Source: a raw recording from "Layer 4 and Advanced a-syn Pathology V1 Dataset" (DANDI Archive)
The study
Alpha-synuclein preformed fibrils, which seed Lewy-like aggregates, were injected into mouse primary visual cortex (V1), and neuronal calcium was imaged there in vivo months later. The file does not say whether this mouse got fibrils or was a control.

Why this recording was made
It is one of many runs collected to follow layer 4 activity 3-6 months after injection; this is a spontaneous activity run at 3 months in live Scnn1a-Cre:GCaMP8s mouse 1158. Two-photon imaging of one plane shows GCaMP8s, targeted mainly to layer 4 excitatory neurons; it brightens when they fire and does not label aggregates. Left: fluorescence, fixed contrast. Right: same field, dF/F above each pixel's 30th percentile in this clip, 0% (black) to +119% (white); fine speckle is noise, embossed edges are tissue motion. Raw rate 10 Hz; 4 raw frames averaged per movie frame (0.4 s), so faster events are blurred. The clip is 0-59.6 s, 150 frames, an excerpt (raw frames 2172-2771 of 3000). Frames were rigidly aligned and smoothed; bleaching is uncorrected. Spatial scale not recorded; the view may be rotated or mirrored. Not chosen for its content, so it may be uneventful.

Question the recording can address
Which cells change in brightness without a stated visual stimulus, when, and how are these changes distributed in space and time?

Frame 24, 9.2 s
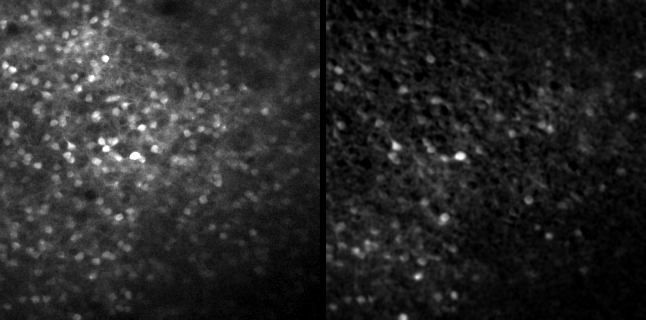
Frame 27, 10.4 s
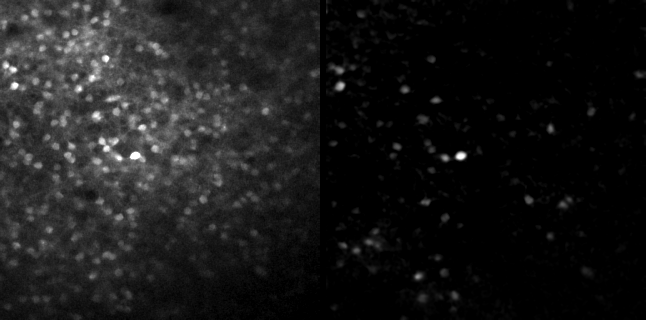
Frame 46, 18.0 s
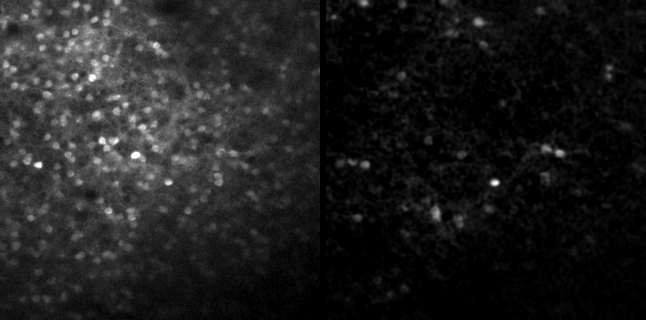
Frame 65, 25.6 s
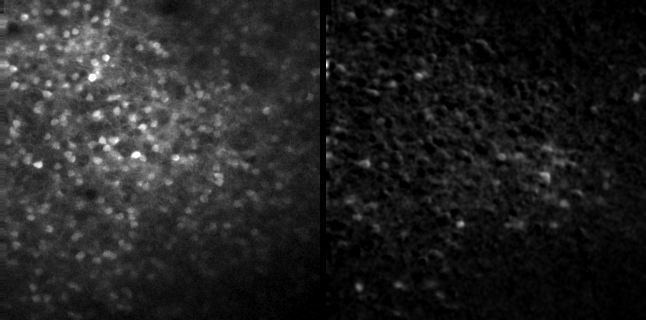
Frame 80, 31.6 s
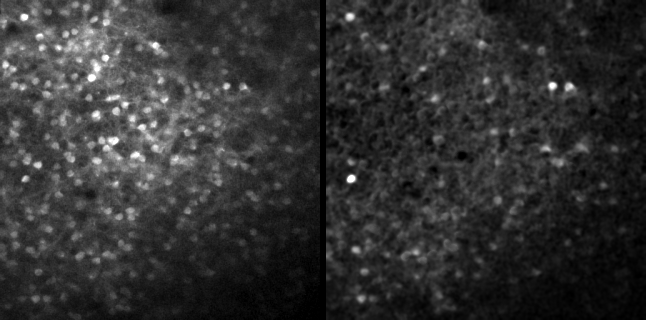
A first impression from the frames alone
The neurons that outlasted the fourth activation later become dark holes during the largest events, and two of them appear to return. Seen: at 13.6-15.2 s these three stand out in the lull. Matching positions by eye, the early leader is a dark hole at 31.6-35.2 s. The neuron below it (bright 8.4-15.2 s) seems to be the dark soma beside the radiating patch at about 40.8-41.2 s. The distant soma (bright 13.6-18 s, modest near 32 s) is dark at 38.8-45.6 s. A soma at the second site is bright again at 59.6 s and one at the third site is modestly bright at 54.4-57.6 s. I see no comparable return of the leader in the sampled frames. A hole inside raised haze means the cell is in its own lowest levels while the surrounding processes are raised. Inference: strongly active cells may enter a seconds-to-tens-of-seconds suppressed state (afterhyperpolarization, synaptic depression or targeted inhibition) just when the network is most active. Alternatives are residual calcium raising the percentile baseline, bleaching of bright cells, or focus drift. The returns argue against simple bleaching.

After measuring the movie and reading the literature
Dark cells mostly reflect a display baseline
Three neurons that were bright early later look like dark holes during network events, but two of the three actually brightened as those events began, so the holes mostly show a cell below a reference set by its own bright periods, not a cell being switched off; a weak dip in the third cell is not excluded.

What could not be tested comes first: the other 2,400 raw frames, axial focus, fibril-versus-control status and cellular mechanism. One test went against my first account: taking the baseline from 20-60 s only, so that early activity cannot raise it, leaves holes in all three cells (leader 6 of 10 event-1 frames, 'margin' 9 and 'below' 5 of 18 event-2 frames). Early activity alone is therefore not the cause.

The reader saw three layer 4 neurons, bright into a lull, appear later as dark holes in the largest events. Three of 3 positions match, and the map holes are there, though brief in the lower cell. Early-active cells are over-represented among holes.

The inference of suppression does not follow. A hole means only that a pixel is at or below its 30th percentile for this minute. In the raw signal, 0 of 3 cells are lowest during the events. The leader and 'margin' brightened from the preceding trough as both events began, with or without neuropil subtraction. The leader also returned, to +34%. In the main clip raw signal in hole frames exceeded the trough in 8 of 12 and 16 of 19 hole cells; across the 20 most early-active cells the rise was no smaller than in the other 379, in a test that detects a 10% drop but not 5%.

Other measurements favour the reader. After 0.7x neuropil subtraction only 4 of 12 and 7 of 19 hole cells exceed their trough. About half of hole points survive a running baseline. There are weak correlations with early activity at event 1 (rho -0.104 and 0.149), and the top 20 rose less than the rest at 24.4 and 48.8 s. The lower cell dipped at 33-35 s at every neuropil weight, though on a decaying transient and with lower frames elsewhere. Some cells may thus participate weakly.

In 5 of 5 other movies the map association recurs, exceeding the shifted null in 1 (mouse 1270, which shows a slow decline). The rise-while-dark result is not general: only 34-53% of hole points are above trough in four of them.

Processing could have produced the appearance: a 60 s excerpt, a clip-wide percentile and clipping at zero define the black; 0.4 s averaging could hide brief changes. Nearest opened work is FISSA on false negatives from neuropil subtraction and a fibril study using sliding low-percentile baselines. I judge the holes mainly a display effect in this clip, about 80%, with nothing new established.

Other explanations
1. History-dependent suppression as a rule: about 4%. For: items 1-5 above, map association. Against: 0 of 3 cells lowest in events, top-20 cells not lower (a 10% effect would have been seen), 0% of top-20 fall at the 31.6, 39.6 and 40.0 s peaks.

2. Weak participation: hole cells rise less than their surround without being suppressed below their own level. About 35%, compatible with the display account. For: 8 of 12 and 7 of 19 are below trough only or mainly after subtraction (4/12, 7/19 above). Against: depends on weight; with 0.3x subtraction 7 of 12 and 10 of 19 are above.

3. A true local dip in 'below' (about 30%): negative at 33.2-35.2 s at every weight from 0 to 1 (-21 to -81), so it is not only over-subtraction. Against: reference trough is on the tail of a 26 s transient, and 4-20 frames outside the events are lower at every weight; at 40.4-42 s the sign depends on the weight (+25 to -24).

4. Bleaching, focus drift or activity ending: cannot be the leader's whole story because it recovers (rim 478 to 611); may explain 1270's whole-minute decline (inference). Axial focus not measurable.

5. Left-panel saturation: up to 98% of leader soma pixels early; it understates its changes and cannot create the rise.

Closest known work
Nearest opened: PMC5823956 (FISSA; passages read). Same: processing can produce false negative signals in somata near active neuropil; uses a 5th-percentile baseline. Differs: its cause is neuropil subtraction, here mainly the percentile reference of a short clip.
PMC8643497 (passages read). Same: fibril-injected mice, awake two-photon imaging of spontaneous activity; uses neuropil correction and sliding 8th-percentile baseline. Differs: layer 2/3 somatosensory, striatal injection; the passages read report increased activity and synchrony, not suppression after activity.
Not opened (openings only): PMC7468258 and PMC2358950 (slow afterhyperpolarization after spike bursts); PMC13449929 (cortical excitability after spontaneous bursts in preterm infants, EEG).
Left as new: nothing established.

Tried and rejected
Lateral misregistration and wrong-cell matching; resting brightness alone; bleaching alone for the leader; 'early activity alone raised the reference' (rejected: holes persist with a 20-60 s baseline). Circular-shift null (top-20 0.121 vs 0.296): shows the association is expected from the percentile definition, but it also breaks each cell's real coupling to the network, so being below it does not by itself exclude suppression in a few cells. Forward-in-time link: activity at 52-59.6 s also predicts holes at 31.6-45.6 s (rho 0.25), less strongly than activity at 8.4-18 s (0.33), and later activity predicts early holes (0.13-0.22). Not possible here: the other 2,400 raw frames, axial focus, fibril versus control comparison, and any test of mechanism.

